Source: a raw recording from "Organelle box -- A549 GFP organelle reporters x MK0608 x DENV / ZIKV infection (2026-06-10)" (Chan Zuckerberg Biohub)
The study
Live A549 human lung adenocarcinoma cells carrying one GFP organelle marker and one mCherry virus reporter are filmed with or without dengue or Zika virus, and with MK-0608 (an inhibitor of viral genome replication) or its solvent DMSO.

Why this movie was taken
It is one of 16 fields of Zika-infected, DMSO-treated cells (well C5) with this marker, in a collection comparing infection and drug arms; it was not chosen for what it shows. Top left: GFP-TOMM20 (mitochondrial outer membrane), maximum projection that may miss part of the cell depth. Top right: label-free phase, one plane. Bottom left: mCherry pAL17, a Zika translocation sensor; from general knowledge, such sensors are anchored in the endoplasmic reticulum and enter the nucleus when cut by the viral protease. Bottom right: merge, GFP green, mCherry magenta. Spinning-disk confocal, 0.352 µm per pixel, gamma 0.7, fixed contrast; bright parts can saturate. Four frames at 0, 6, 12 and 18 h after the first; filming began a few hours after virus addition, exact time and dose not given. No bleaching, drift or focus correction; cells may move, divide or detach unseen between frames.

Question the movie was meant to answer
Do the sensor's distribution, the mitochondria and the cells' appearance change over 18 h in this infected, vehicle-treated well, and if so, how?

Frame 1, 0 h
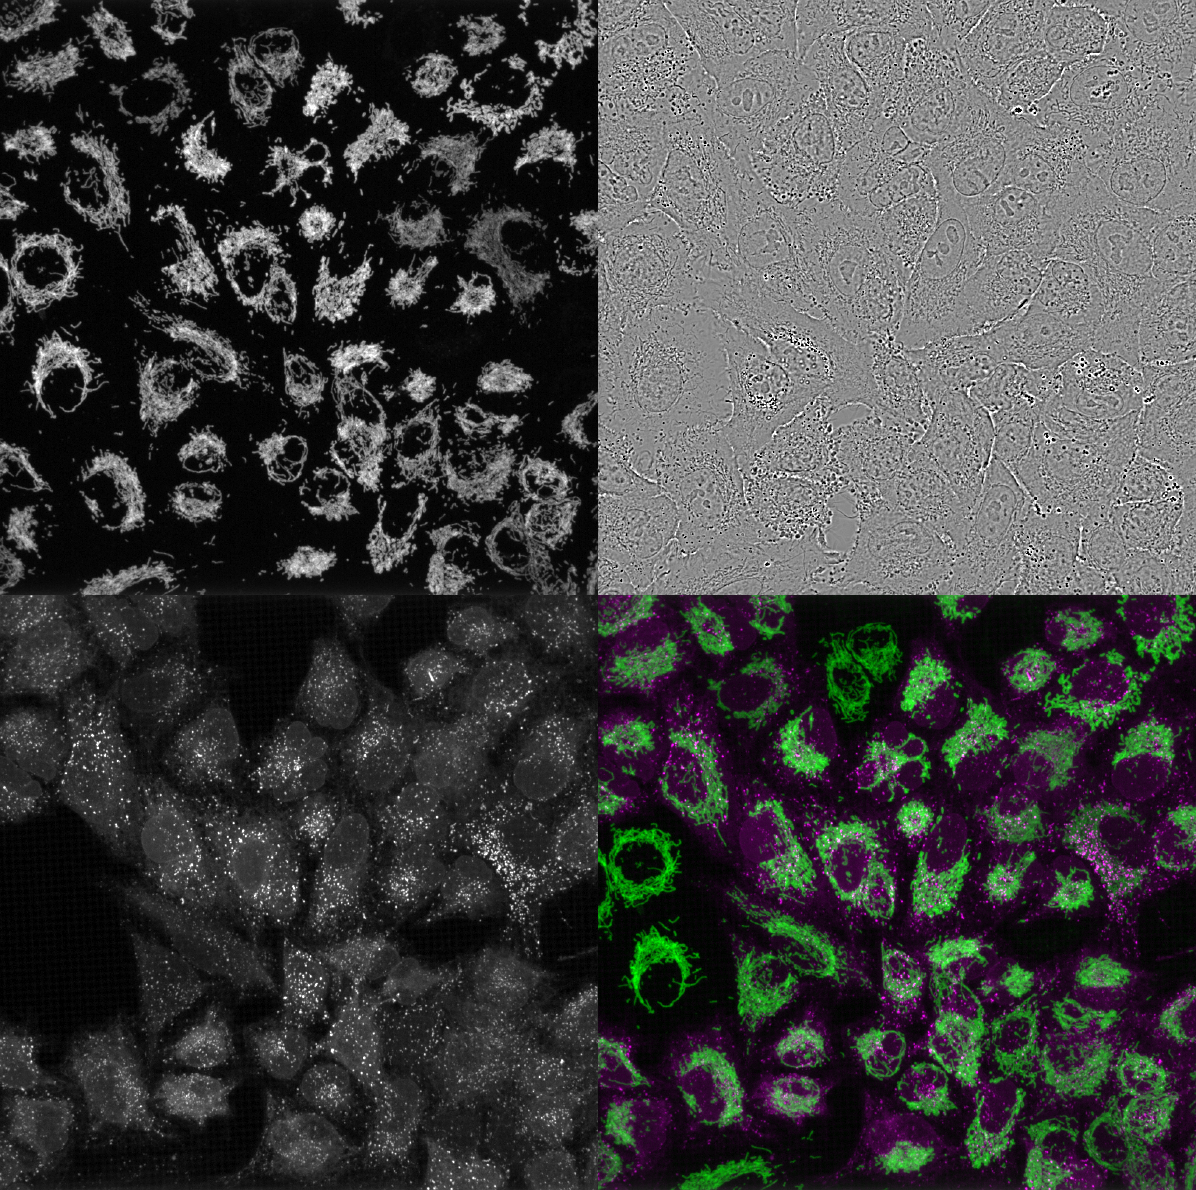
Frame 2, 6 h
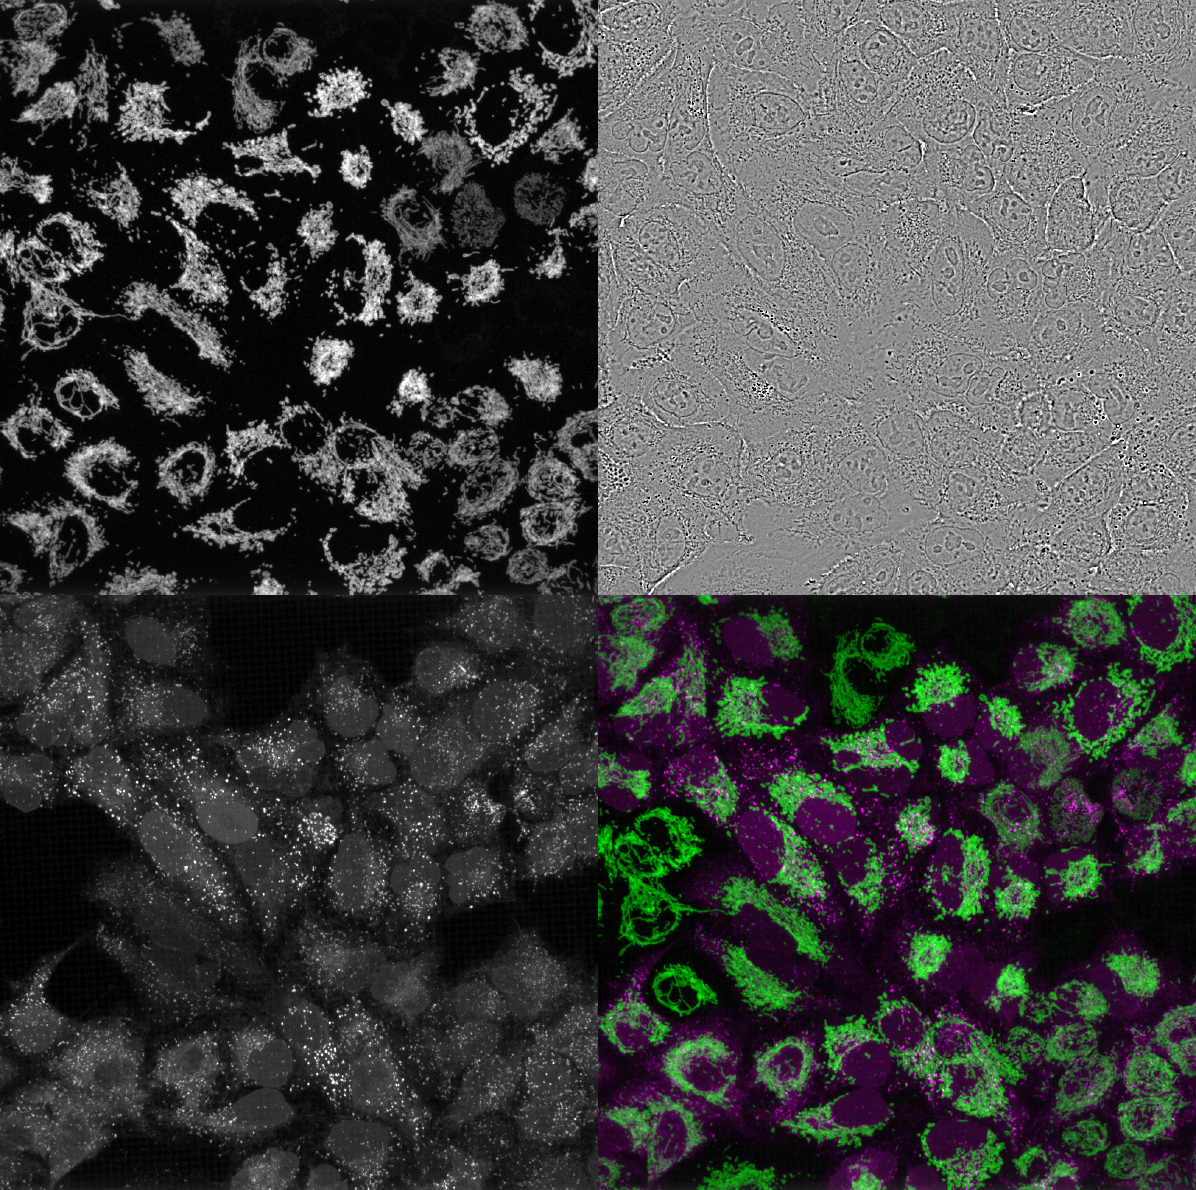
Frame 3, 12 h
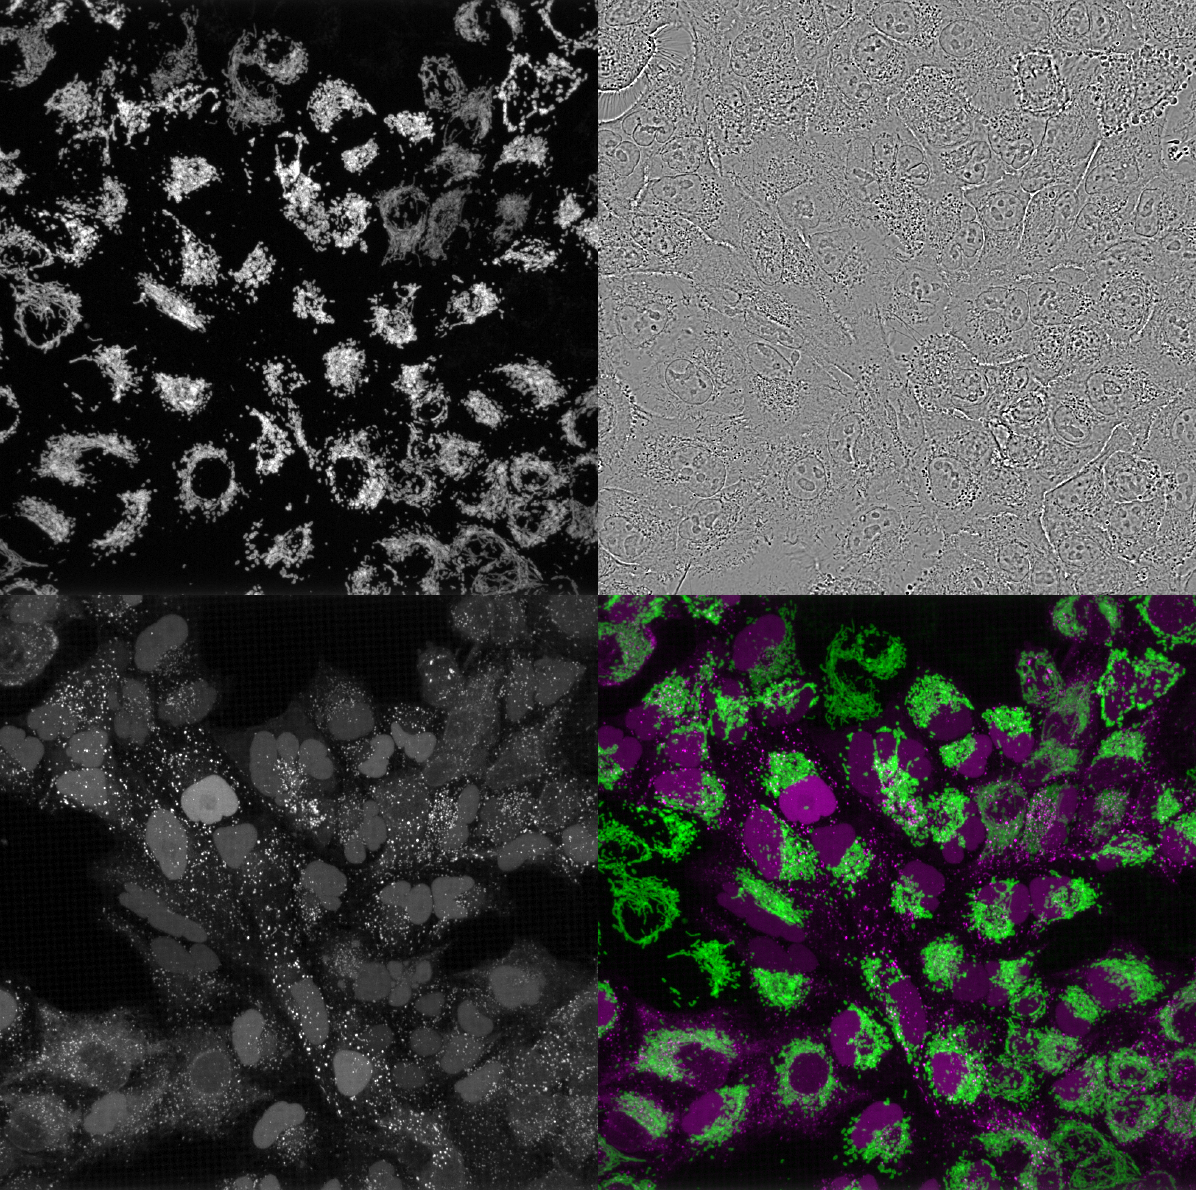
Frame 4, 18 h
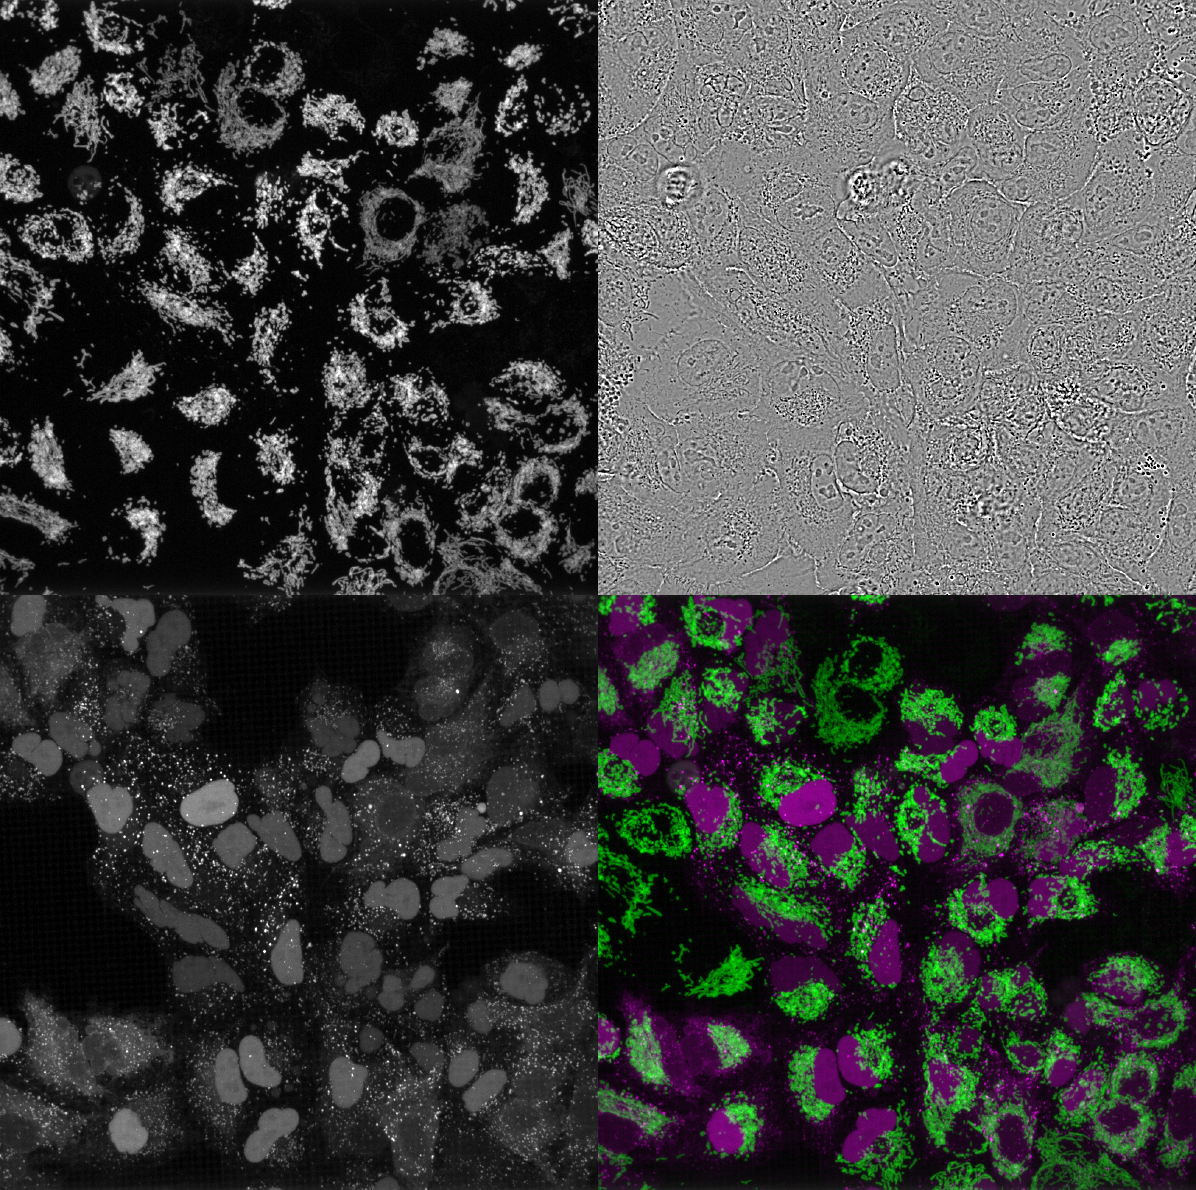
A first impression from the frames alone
Nuclei become notched or kidney-shaped, with mitochondria in the hollow, before most of them gain strong nuclear sensor. Seen in frames: several more nuclei are indented at 6 h, when nuclear mCherry has barely risen, and by 12 to 18 h lobed nuclei beside compact crescents of mitochondria are common. Known: in other Zika-infected cells, ER replication factories sit in a reorganised cytoskeletal cage beside the nucleus. Inference: an unlabelled perinuclear structure presses on the nucleus and gathers the mitochondria, so nuclear shape may reveal infection earlier than this sensor. The sensor must build up before it is visible, so the order may partly reflect its sensitivity. Some uninfected cells also have lobed nuclei.

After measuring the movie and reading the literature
Zika-infected nuclei dent beside a rounded body
In one well of Zika-infected lung cells about half of the sensor-filled nuclei scored at 12 to 18 hours (17 of 36) were notched or lobed, a shape already described in print, and the dent was not shown to come before the infection sensor enters the nucleus.

Three tests are missing. Uninfected nuclei could not be scored at 12-18 h, no viral or ER label was filmed, and prediction of later sensor from early shape was not run. Every infected, vehicle-treated nucleus comes from one well.

What is seen: nuclei mostly round or oval at first are often kidney-shaped or lobed at 12-18 h, in the main field and two others of that well. With labels hidden and sensor brightness matched, I scored 17 of 36 as notched, against 1 of 18 in one infected MK-0608 field. The automatic measure leaned the same way but was not significant (33/83 versus 5/19 at 18 h, p = 0.31), so the drug contrast is suggestive only, and the drugged infection runs late.

Mitochondria lean toward the hollow in 69% of 75 notched nucleus-frames, but the seven notched drug-arm nuclei do so too and uninfected ones were not measured. In selected cells a mitochondria-poor rounded core with faint sensor sits in the hollow, ringed by mitochondria. GFP is a maximum projection, so mitochondria at other depths could contribute to that ring.

The claimed order is not confirmed. At 6 h notching is 12/47 in infected fields and 3/29 in uninfected ones (p = 0.14), uneven between fields, and one of the 12 was lobed already at 0 h. Absolute nuclear sensor is dim then, as the first reader saw, but the nucleus/surround ratio has risen (1.08 versus 0.67, p = 3e-10). Ten of 12 notched nuclei exceed the uninfected maximum, or 7 of 12 with a different ring statistic; 22 of 35 smooth nuclei do too, by the first statistic. Shape does not track the ratio (rho = -0.08). Four selected cells show sensor entry while smooth and a dent six hours later. Two to five notched nuclei lacked clear entry, so some cells may dent first. Hand tracing, overlapping ER and six-hour gaps limit all of this.

The likeliest cause is the viroplasm, the virus's ER-built compartment. That is inferred from print: PMC8699624, which I opened, states that Zika-infected astrocytoma nuclei are typically distorted into a concave bean-like shape beside it. Ordinary A549 irregularity and dying or misdivided cells explain part of the picture. There is no source paper. What is left as new is small: live A549 filming beside a sensor, and a drug contrast to be tested in all 16 C5 and D5 fields at matched sensor level, with dsRNA and ER staining at the end.

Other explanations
1. Ordinary A549 nuclear irregularity or centrosome/Golgi indentation, made visible once sensor fills the nucleus. For: 3/29 uninfected notched at 6 h, the 6 h difference is not significant, uninfected nuclei at 12-18 h unscored, mitochondria also lean to concavities in the drug arm. Against: sensor-filled drug-arm nuclei mostly smooth (17/18 by hidden-label scoring, not confirmed automatically); cells seen changing shape. About 20% as main cause.
2. Failed mitosis, dying cells or toxicity giving multilobed and fragmented nuclei. For: several fragmented nuclei, rounded cells at 18 h. Against: single smooth concavities facing a rounded body. A contributor of unknown size; lobed and kidney forms were not counted separately.
3. Overlap or projection imitating a notch. Likely for some faint 6 h nuclei with bright ER over one side (m5, m6); unlikely for sharp 12-18 h edges.
4. Sensor accumulation deforming nuclei. Against: brighter nuclei are more convex (rho = +0.41 at 12 h, +0.29 at 18 h), drug-arm nuclei smooth. Under 5%.

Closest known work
PMC8699624 (opened), nearest: in SNB19 astrocytoma cells at 24 h Zika forms a mature ER viroplasm beside the nucleus in 79% of infected cells, and 'the nucleus is typically distorted into a concave bean-like shape adjacent to the viroplasm'. Same: virus, dent, rounded juxtanuclear body. Differs: glioma cells, stained for viral proteins and ER; no protease sensor; mitochondrial ring or MK-0608 not seen in the passages read. Left as new: A549 live filming beside a sensor, the mitochondrial ring in selected cells, and the unconfirmed drug contrast.
PMC13288479 (passages opened; abstract): Zika replication vesicles cluster on one side of the nucleus in A549 and other cells; no nuclear dent in passages searched.
PMC13517270 (passages opened): Zika NS3 alone assembles a compartment-like structure; no nuclear-shape match.
PMC10754076 (word search, no match; abstract): perinuclear main replication compartments, live.
PMC9640912 (word search, no match) and PMC5850402 (no nuclear-shape match): live protease-cleavable reporters.
The first reader's cytoskeletal-cage paper was not found and not opened.

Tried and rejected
Local-threshold and multi-threshold segmentation: outlined puncta and cytoplasm in sensor-negative cells; used only for bright nuclei. Automatic C5 versus D5 solidity: not significant. Prediction of later sensor from 6 h shape: not run, since most 6 h nuclei already have a raised ratio and cells are hard to link over 6 h. Artefact checks: mCherry saturation below 0.1% of pixels; ratios were computed after undoing gamma, so display scaling and uniform bleaching cannot create them, but loss of sensor from the surrounding cytoplasm or cell thinning could raise a ratio without nuclear entry. GFP is a maximum projection, so mitochondria above or below the nucleus can appear in a hollow or as a ring; depth of the mCherry view is not stated. The time strips are selected examples, not a sample.

